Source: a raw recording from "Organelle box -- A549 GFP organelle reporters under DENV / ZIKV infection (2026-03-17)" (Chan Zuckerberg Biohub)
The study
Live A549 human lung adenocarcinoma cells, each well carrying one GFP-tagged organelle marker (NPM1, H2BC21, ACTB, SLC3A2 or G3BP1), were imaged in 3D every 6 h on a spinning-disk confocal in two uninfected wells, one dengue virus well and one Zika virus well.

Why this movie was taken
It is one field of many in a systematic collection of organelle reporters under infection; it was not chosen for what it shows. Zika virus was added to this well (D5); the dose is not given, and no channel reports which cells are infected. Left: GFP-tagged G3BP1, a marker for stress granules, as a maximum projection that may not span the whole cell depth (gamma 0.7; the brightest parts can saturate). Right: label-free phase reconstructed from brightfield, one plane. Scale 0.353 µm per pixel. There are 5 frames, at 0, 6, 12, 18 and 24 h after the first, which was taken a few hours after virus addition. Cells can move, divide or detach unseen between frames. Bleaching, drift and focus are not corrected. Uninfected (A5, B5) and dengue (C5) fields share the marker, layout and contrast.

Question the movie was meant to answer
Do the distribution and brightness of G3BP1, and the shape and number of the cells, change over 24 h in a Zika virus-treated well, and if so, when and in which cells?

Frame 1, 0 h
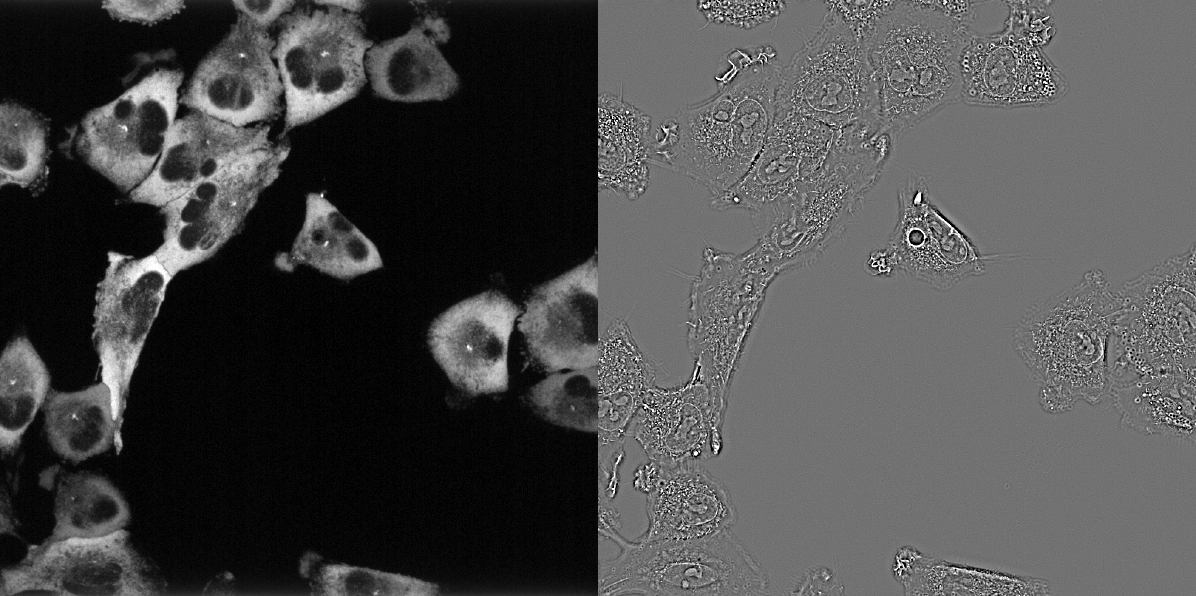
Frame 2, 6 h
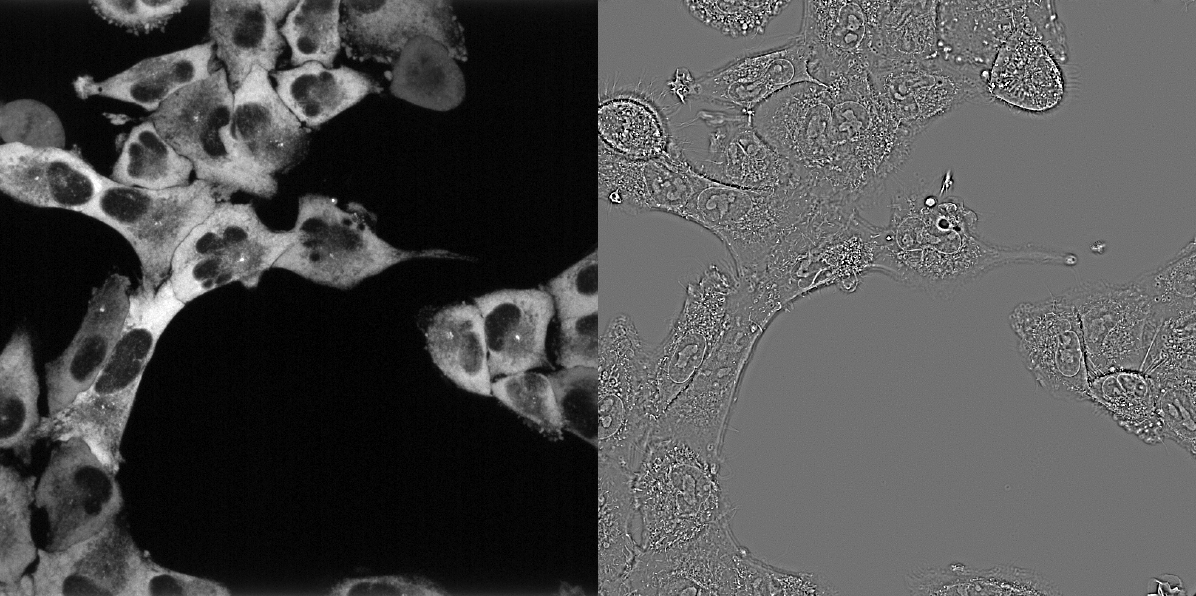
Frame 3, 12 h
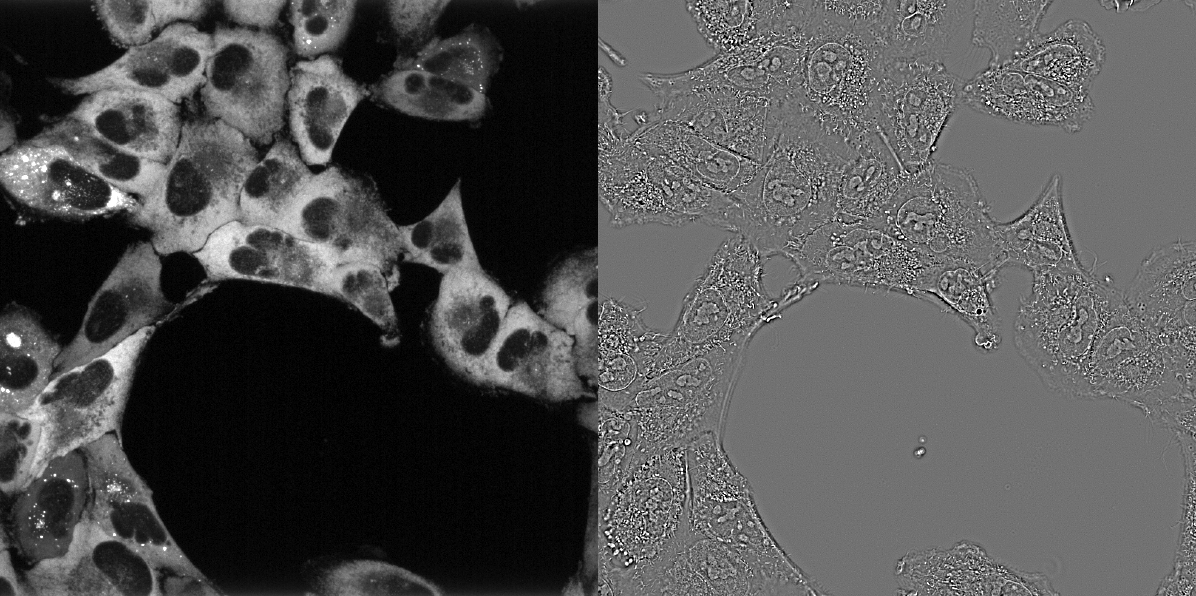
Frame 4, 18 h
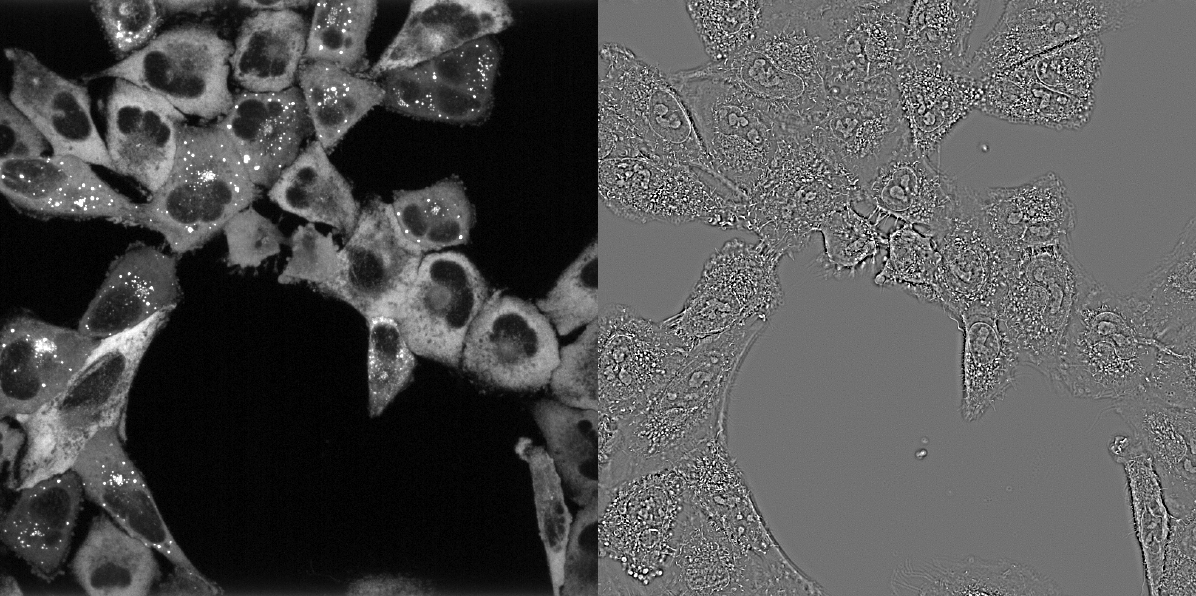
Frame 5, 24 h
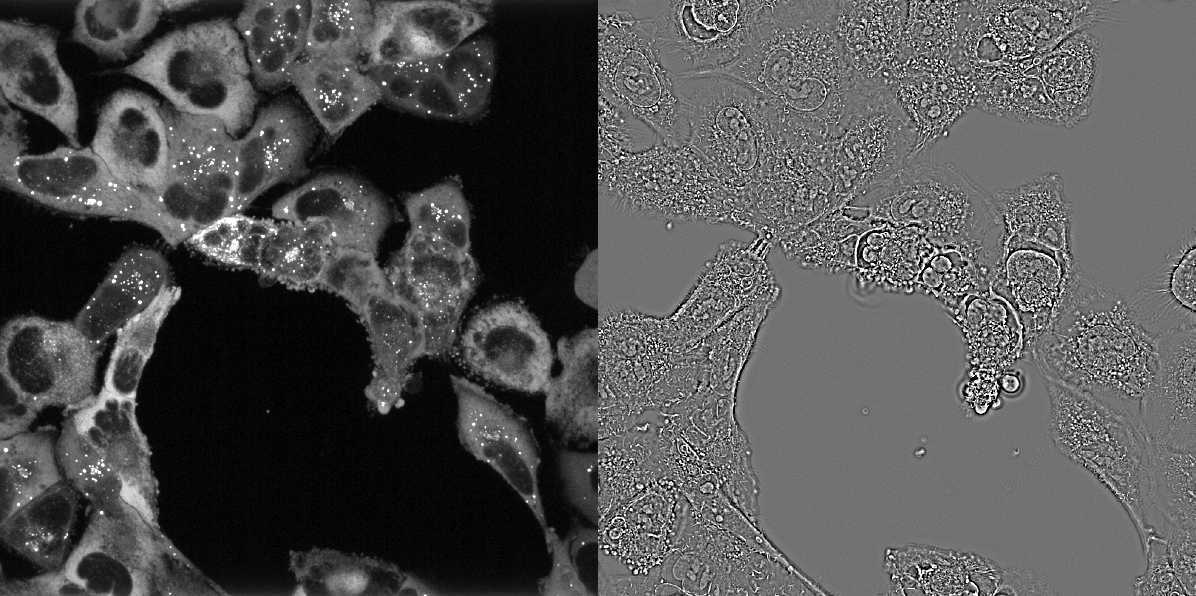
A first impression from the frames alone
G3BP1 condenses into small round bodies cell by cell, with all-or-none differences between touching neighbours. Scattered bodies are absent at 0 and 6 h, present in a minority at 12 h, and in about half of the cells by 24 h, while directly adjacent cells keep G3BP1 fully dispersed. By the earlier comparison, uninfected fields stay almost free of granules. Zika is often reported to suppress stress granules, so a sustained, widespread response is notable. Cell-autonomous sensing of viral RNA is inferred. The small, round shape leaves open PKR-driven stress granules or RNase L-dependent bodies.

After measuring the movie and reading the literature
Zika-treated cells clump G3BP1 one by one
In one field of lung cells given Zika virus, about 6 of 30, then 14 of 33, then 19 of 35 cells gathered the protein G3BP1 into many small round bodies over 12 to 24 h while touching neighbours often did not; this resembles a known antiviral RNA-destroying response, but neither infection nor that response was tested.

Not testable here: which cells are infected, whether RNase L or PKR is active, and whether a second Zika well agrees. No infection marker, knockout or replicate Zika well exists.

The observation holds. G3BP1 is diffuse at 0 and 6 h; about 6 of 30 cells carry many small bodies at 12 h, 14 of 33 at 18 h and 19 of 35 at 24 h (unblinded eye counts). Granular and dispersed cells touch in the same frame. Clustered spots number 19, 21, 90, 287 and 393. Two more Zika fields of the same well rise at 12 h, one dengue field at 18 h; two uninfected fields stay near zero except for one granular A5 cell. Limits: a single juxtanuclear spot is common everywhere, some cells are intermediate, one of the six earliest granular cells seems to lose its bodies by 24 h, and ZIKV_8 spots fall from 229 to 199. 'All-or-none' is visual only.

The bodies could be PKR-driven stress granules or RNase L-dependent bodies. In A549 cells with RNase L, dsRNA gives small round bodies rather than stress granules, and G3BP1 shifts towards the nucleus in an RNase L-dependent way. Here the nuclear/cytoplasmic ratio is 0.20 in granular cells against 0.076 in dispersed and in uninfected cells; 14 of 20 granular cells, 4 of 22 dispersed and 2 of 18 uninfected exceed 0.14, a cut chosen afterwards. Against this, 6 of 20 granular cells look ordinary, dengue cells show no median nuclear gain, only 3 of 6 conversions show a clear nuclear rise, and the first placement of points found no difference in the main movie. I hold RNase L-dependent bodies at about 65%.

Projection: a maximum projection of limited depth can hide bodies and add cytoplasm over the nucleus, so it could contribute to the ratio and to false negatives. It is unlikely to make scattered bodies in virus-treated fields and almost none in controls. Six-hour gaps make cell matching an inference; saturation and downsizing limit size and shape.

The nearest paper opened is PMC9651596: many dengue-infected A549 cells form these bodies, and about half do not activate RNase L. What is left is a live onset in a Zika-treated well. 'Zika suppresses stress granules' is not contradicted: that work used Huh7 and found foci in 1 to 25% of infected cells.

Value: a useful time course of a known kind of response. The decisive test is the same movie in RNase L-knockout and PKR-knockout reporter cells, ending with dsRNA staining.

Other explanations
1. PKR/eIF2α stress granules as the main form (about 20%). For: some cells have large or irregular bodies and a dark nucleus (left edge and x13,y338 at 12 h); 6 of 20 granular cells have no raised ratio; SGs reported in 10% of ZIKV-infected A549 cells at 24 h, nearly all p-eIF2α positive (PMC10830107; genotype for that panel not verified in the passages read). Against: most bodies are small and scattered, and most ratios are raised.

2. Mixture or conversion of stress granules to RLBs, without one form dominating (about 10%). For: the left-edge cell goes from irregular bodies at 12 h to discrete round ones at 18 h; RNase L shrinks preformed SGs to RLB size (PMC7008361). Against: live imaging of dsRNA-treated wild-type A549 saw RLBs only; one cell, 6 h gaps.

3. Other causes (about 5% together). General stress or a well effect: the two uninfected wells, one confluent by the end, stay almost free, but each virus has one well. Dying cells: some granular cells bleb or round at 24 h, but about 5 of 6 granular 12 h cells are still present and granular at 24 h. Imaging artefact: adjacent cells in the same frame differ under fixed contrast.

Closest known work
Nearest: PMC9651596 (opened, passages). Same: A549; many DENV2-infected wild-type cells assemble RLBs, about half of infected cells do not activate RNase L; the G3BP1 nuclear/cytoplasmic ratio rises with RNase L after poly(I:C). Differs: fixed, 48 h; dengue rather than Zika; in infected cells the nuclear shift is shown for PABPC1. Left as new here: only the live onset at 6 h steps in a Zika-treated (and a dengue-treated) well, with the G3BP1 ratio in the same cells.

PMC7008361 (opened, passages). Same: small round G3BP1 bodies, A549 and U-2 OS, live imaging. Differs: poly(I:C), no virus in the passages read.

PMC10830107 (opened, passages). Same: A549 with ZIKV, G3BP1; RNase L-dependent rRNA cleavage after ZIKV; RLBs and SGs defined. Differs: fixed at 24 h, SGs in 10% of ZIKV-infected cells, no live onset.

PMC8177694 (opened, passages). Same: cell-to-cell heterogeneity of RNase L activation in DENV-infected A549. Differs: read by mRNA loss, not G3BP1 bodies.

PMC6613768 (opened, passages). 'Zika limits stress granules': 1 to 25% of infected Huh7 cells have foci, depending on marker. Differs: Huh7, antibody, one time.

PMC7307175, PMC13426940, PMC11234502: abstract openings only, not opened.

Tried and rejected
Relative-contrast spot detector: rejected because it scores cytoplasmic texture in controls. First nuclear/cytoplasmic measurement: some hand points fell off cells (ratios above 1); it gave p=0.61 in the main movie, 0.11 in DENV_8 and 0.014 in ZIKV_7. Repeated once with corrected points, local refinement, background subtraction and uninfected cells; the choice of nuclear minimum and cytoplasmic maximum was made after seeing a check. Granular cells being intrinsically dim: cytoplasm is lower than in dispersed neighbours (0.29 vs 0.49, p=0.004) but not than in uninfected cells (0.30, p=0.53); in the six conversions cytoplasm falls, with bleaching and protein loss not separated. Not done: spatial clustering of granular cells, sister-cell analysis, phase-panel measurement, blinded counts, per-cell spot distributions.

